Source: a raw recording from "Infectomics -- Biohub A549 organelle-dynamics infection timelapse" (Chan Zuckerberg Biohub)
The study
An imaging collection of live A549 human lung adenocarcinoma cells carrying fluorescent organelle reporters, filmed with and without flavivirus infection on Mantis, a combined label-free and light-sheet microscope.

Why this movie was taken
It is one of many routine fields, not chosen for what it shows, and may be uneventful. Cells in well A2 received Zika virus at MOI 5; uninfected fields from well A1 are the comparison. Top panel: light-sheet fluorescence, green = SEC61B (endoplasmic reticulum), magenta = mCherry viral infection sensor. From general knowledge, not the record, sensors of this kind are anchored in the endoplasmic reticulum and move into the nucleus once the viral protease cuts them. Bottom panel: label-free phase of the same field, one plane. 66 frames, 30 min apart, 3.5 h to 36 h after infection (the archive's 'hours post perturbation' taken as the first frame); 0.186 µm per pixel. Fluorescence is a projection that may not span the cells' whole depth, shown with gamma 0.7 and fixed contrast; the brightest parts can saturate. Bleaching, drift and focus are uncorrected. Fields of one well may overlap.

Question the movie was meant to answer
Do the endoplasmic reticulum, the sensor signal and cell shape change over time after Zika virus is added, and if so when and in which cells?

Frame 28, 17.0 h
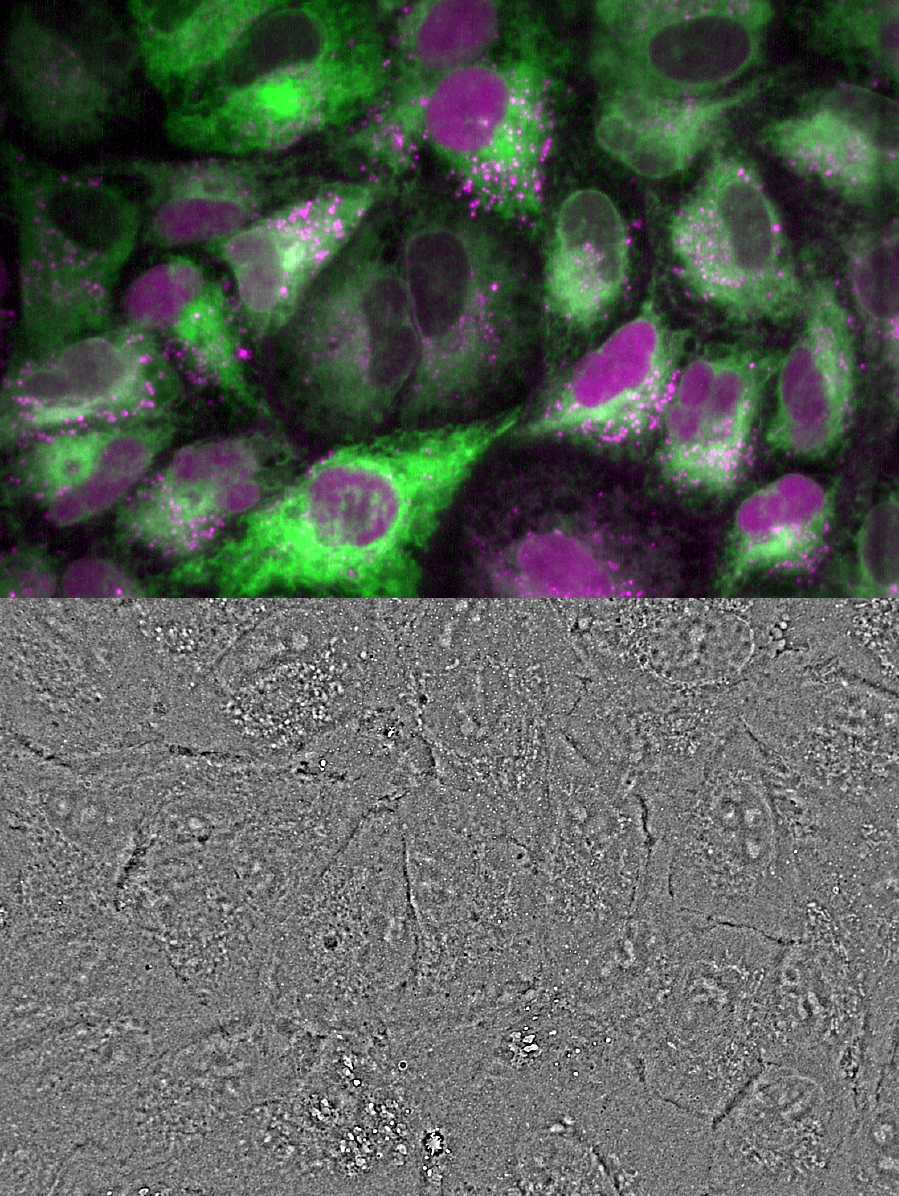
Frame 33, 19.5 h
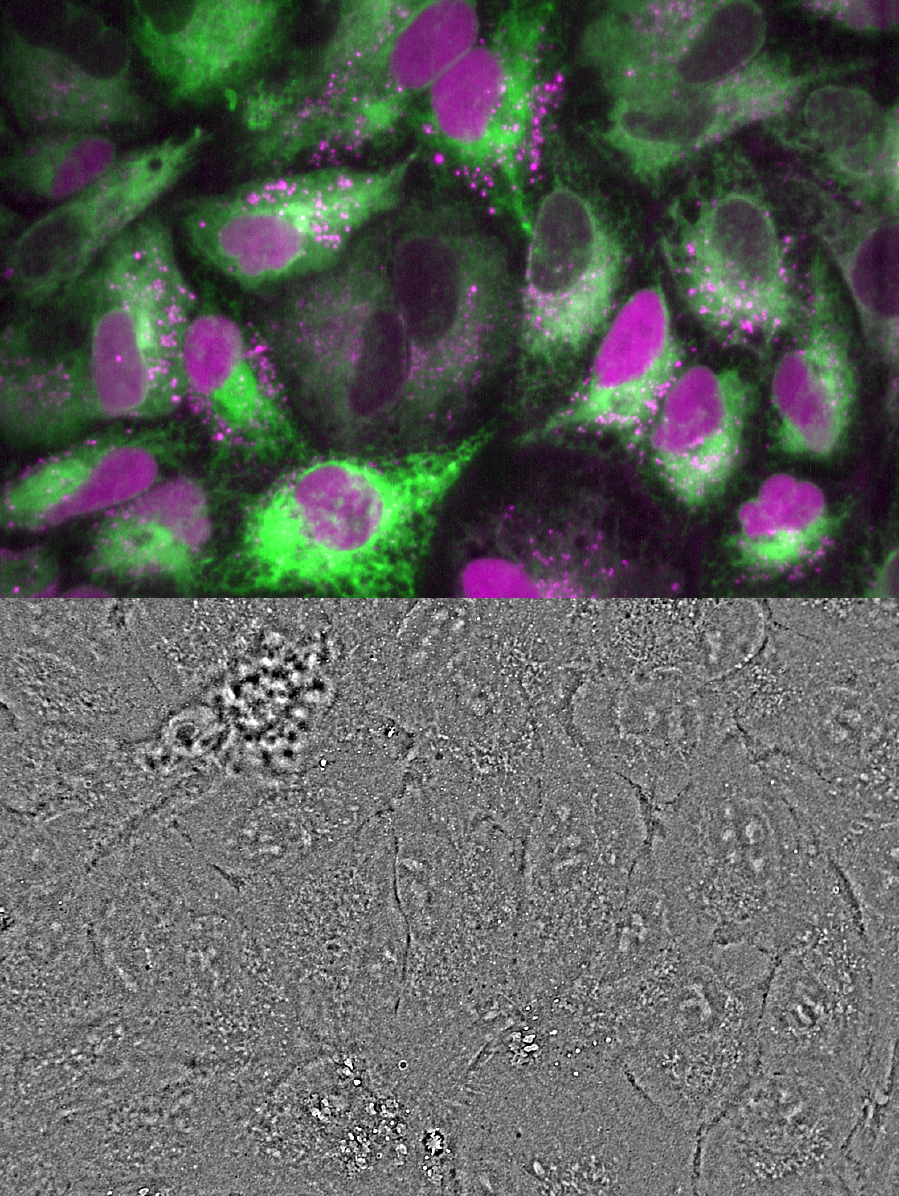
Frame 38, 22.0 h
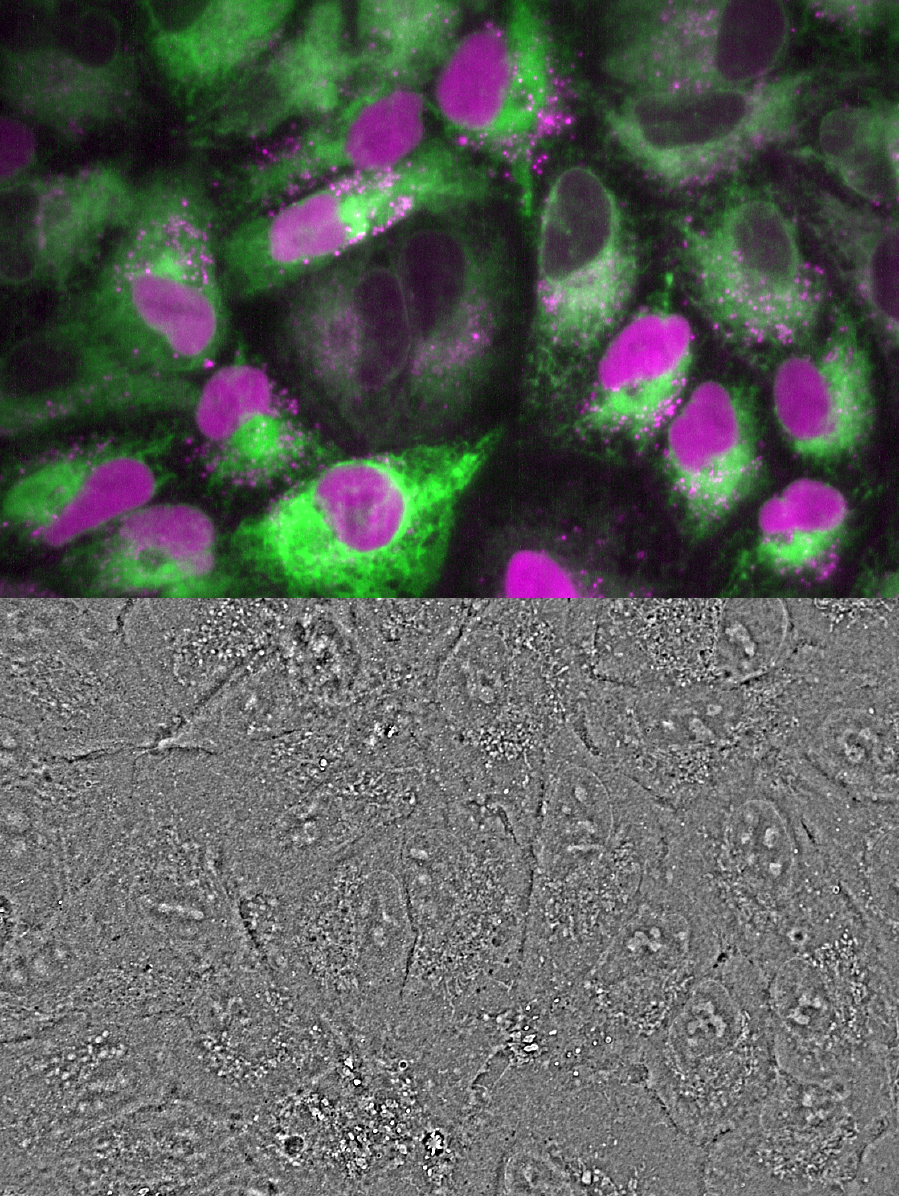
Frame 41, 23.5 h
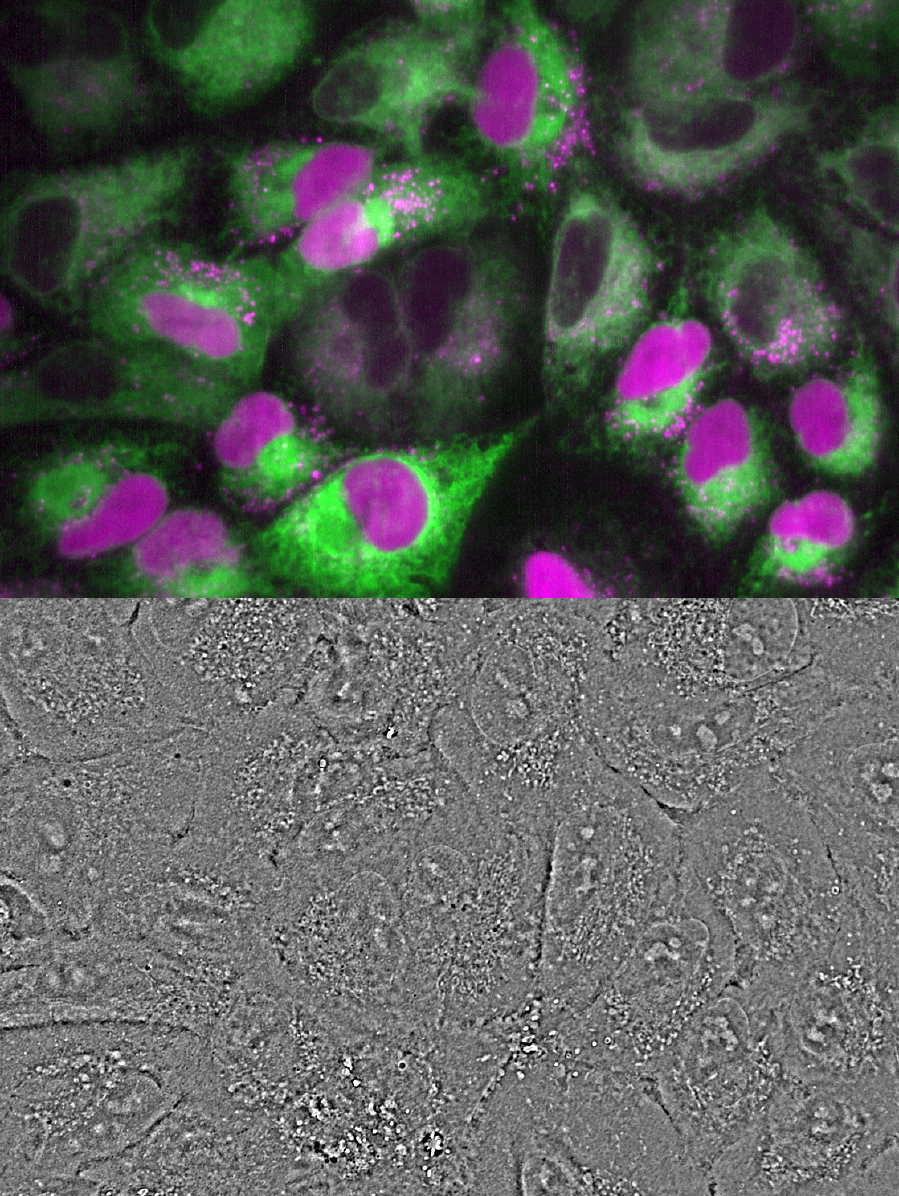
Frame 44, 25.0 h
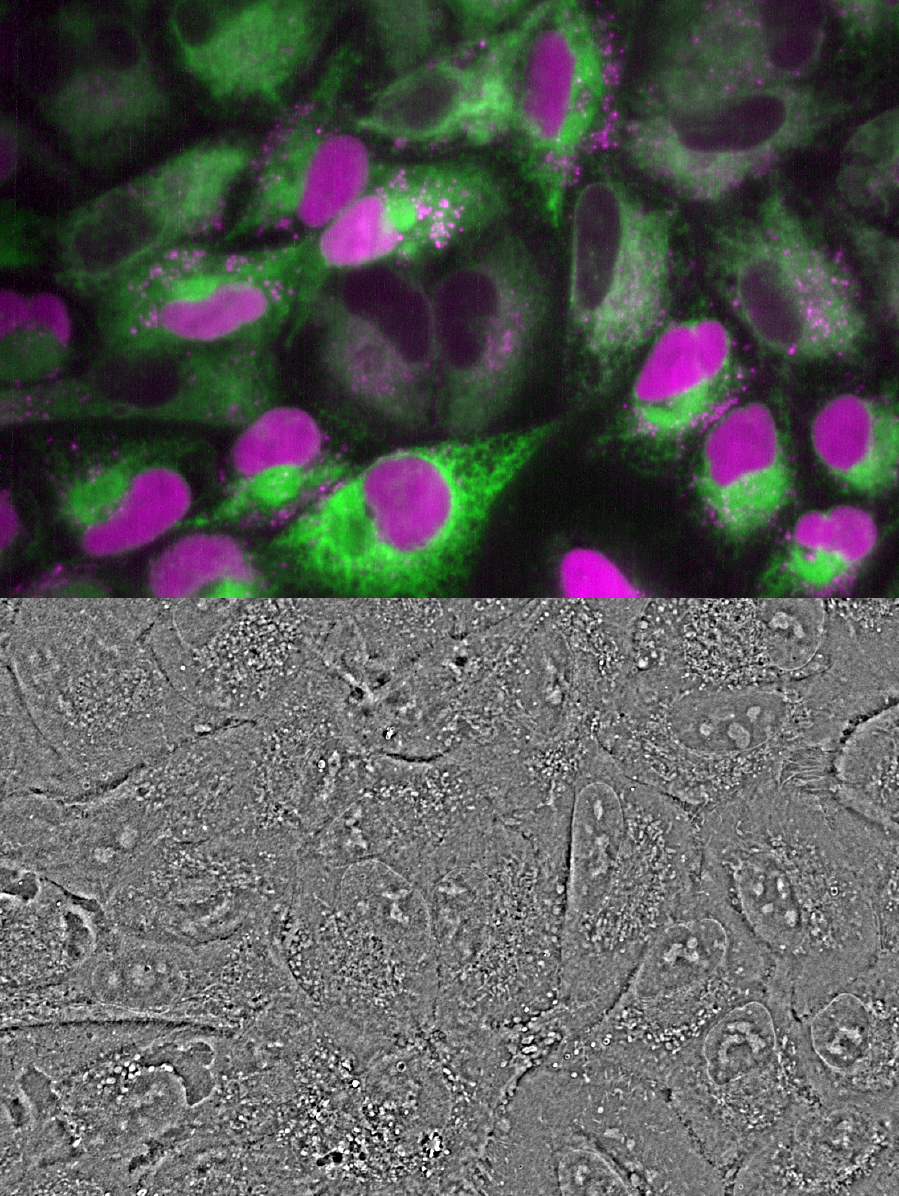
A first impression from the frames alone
Sisters separated for about 13 h become sensor-positive close together. Frames: both daughters rebuild dark nuclei at 17 h, move apart into different neighbourhoods, stay near baseline to about 28 h, and both rise over about 29-33 h. Sisters from the 6.5 h and 11.5 h divisions also turned positive near each other in time. Inference: they may share a slowly progressing infection inherited from the mother, a shared permissive state, or similar sensor level. The long delay makes this pair more informative than the early ones.

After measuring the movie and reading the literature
One sister pair shows late Zika signal together
In one pair of sister lung cells, born 16.5 hours after Zika virus was added, an infection sensor entered both nuclei 13 to 16.5 hours later and 1 to 2.5 hours apart, but the two stayed close neighbours and an unrelated cell lit up at nearly the same time, so a shared inheritance is not shown.

What could not be settled comes first. The movie does not show when virus enters a cell, sister gaps were not compared with those of unrelated neighbours at equal distance, and tight sister timing did not clearly repeat in other fields.

What is seen is simple. A cell in the upper right divides at 16 h with no sensor in its nucleus. Both daughters can be followed from 16.5 h to 36 h. Their nuclei clear, reach a minimum near 24.5-27 h, then fill. By five rules the elongated daughter starts at 29.5-30.5 h and the upper one at 31-33 h, a gap of 1-2.5 h. The first reader's observation holds for this one pair, except that the sisters did not part: they stay 24-43 um from each other.

Could image processing have made it? The fluorescence is a projection that may miss depth, reduced in size, gamma-adjusted and 8-bit. ER above a nucleus could add red, but nuclear green falls as red rises. Gamma was inverted. Frames are not averaged over time. Depth, focus and bleaching can shift threshold times by a frame or more, so the exact gap is soft; the rise itself, about threefold in both nuclei with dark neighbours, is not.

Is it more than coincidence? In the main movie 4 of 4 early pairs in which both sisters turned positive agree to 1-3 frames, and 1 pair is negative in both. Shuffling partners gives larger gaps (p=0.0004 with 6 pairs; 0.028 with the 4 early ones), without matching for position or sensor level. Several measurements point the other way. On the absolute rule the unrelated cell a4 (28.5 h) is closer in time to the first sister (29.5 h) than the second sister is (31.5 h). Four pairs in the other four fields have gaps of 4, 7, 1 and 7 frames, no better than shuffled early cells of the main movie. One pair there is probably discordant, with a break in the track of one sister. About 3 of 7 late negative cells convert, so two converting sisters are not rare.

Why these two? Late local conversion of two similar neighbours is favoured (0.6). A positive cell comes to touch one of them. Inherited infection and inherited state remain possible (0.15 each); against inheritance, the interval from division is about twice that of earlier pairs, and 30 h is late beside the 8-12.5 h of a similar A549 sensor (PMC5850402).

The record reports nothing on this. Sister similarity is known for transcription and drug response (abstracts). One late pair is what is added. No claim is made beyond the pairs counted here, all from one well.

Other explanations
1. Infection inherited from the mother. Probability 0.15. For: small gaps in 4 of 4 early main-movie pairs with both members positive; in M5 an early-positive unrelated cell lies near both sisters, 26-40 um apart. Against: division to onset is 13-16.5 h here but about 5.5-8 h in M2-M5; published sensor entry is at 8-12.5 h; probable discordant pair O3a; wider gaps in other fields.
2. Shared permissive or antiviral state. Probability 0.15. For: negative pairs agree (M8, O5e, O5b), though most were short-lived or the movie ended. Against: not separable from proximity; O3a.
3. Similar sensor level or size making threshold times agree. As main cause 0.07; end levels 0.38 and 0.29 are similar, but ratio rules also give 1 h.
4. Artefact (lineage error, ER overlap, projection, display). 0.03; see full report.

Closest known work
Nearest opened: PMC5850402 (passages read): A549 with an ER-tethered Zika protease sensor, live; nuclear entry at 8-12.5 h at MOI 10. Same cells and sensor principle; the passages returned for 'daughter' and 'division' show no sister analysis. What is left as new: the timing of one late sister pair.
PMC9640912 (passages read): dengue reporter with ER marker in U2OS, entry from about 8 h, reporter/ER ratio in the nucleus, as used here; no sister comparison in the passages returned.
Abstract only: PMC9910831 (transiently heritable interferon fates); PMC6299096 (sister fates under cisplatin, not due to proximity), PMC6418128 (sister transcription), PMC6039982 (A549 pedigrees under a toxin).
No paper timing flavivirus sensor entry in sisters was found in five searches (the last off target).

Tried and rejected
- Automatic mitosis detection: 190 candidates in the main movie, replaced by viewing.
- Field overlap: only spurious edge-strip correlations.
- O2e, field 000001: no division on closer view.
- O3b, field 001001: no flooding by eye, automatic onsets false.
- M6a and several other automatic tracks were noisy and judged by eye.
- Control tracks: several drifted onto puncta; 2 of 5 crossed the absolute rule and 1 of 5 ratio>2, falsely by eye, so the rules are only safe on checked tracks.
- Other movies, onset frames: O2a 30/34 absolute, 31/41 ratio>1.6, 39/43 ratio>2; O3c 25/25, 26/37, 34/41; O4c 23/27, 23/27, 26/27; O5a 32/33, 34/40, 34/41.
- O3a (born 4 h): right daughter negative until it divides again at about 28.5-29 h; left daughter appears positive from about 18 h, but its nucleus is unseen at the lower edge in frames 24-29, so identity is probable only.
- 'Loosest visual reading 0.5-1 h' in the first draft was not measured; removed.

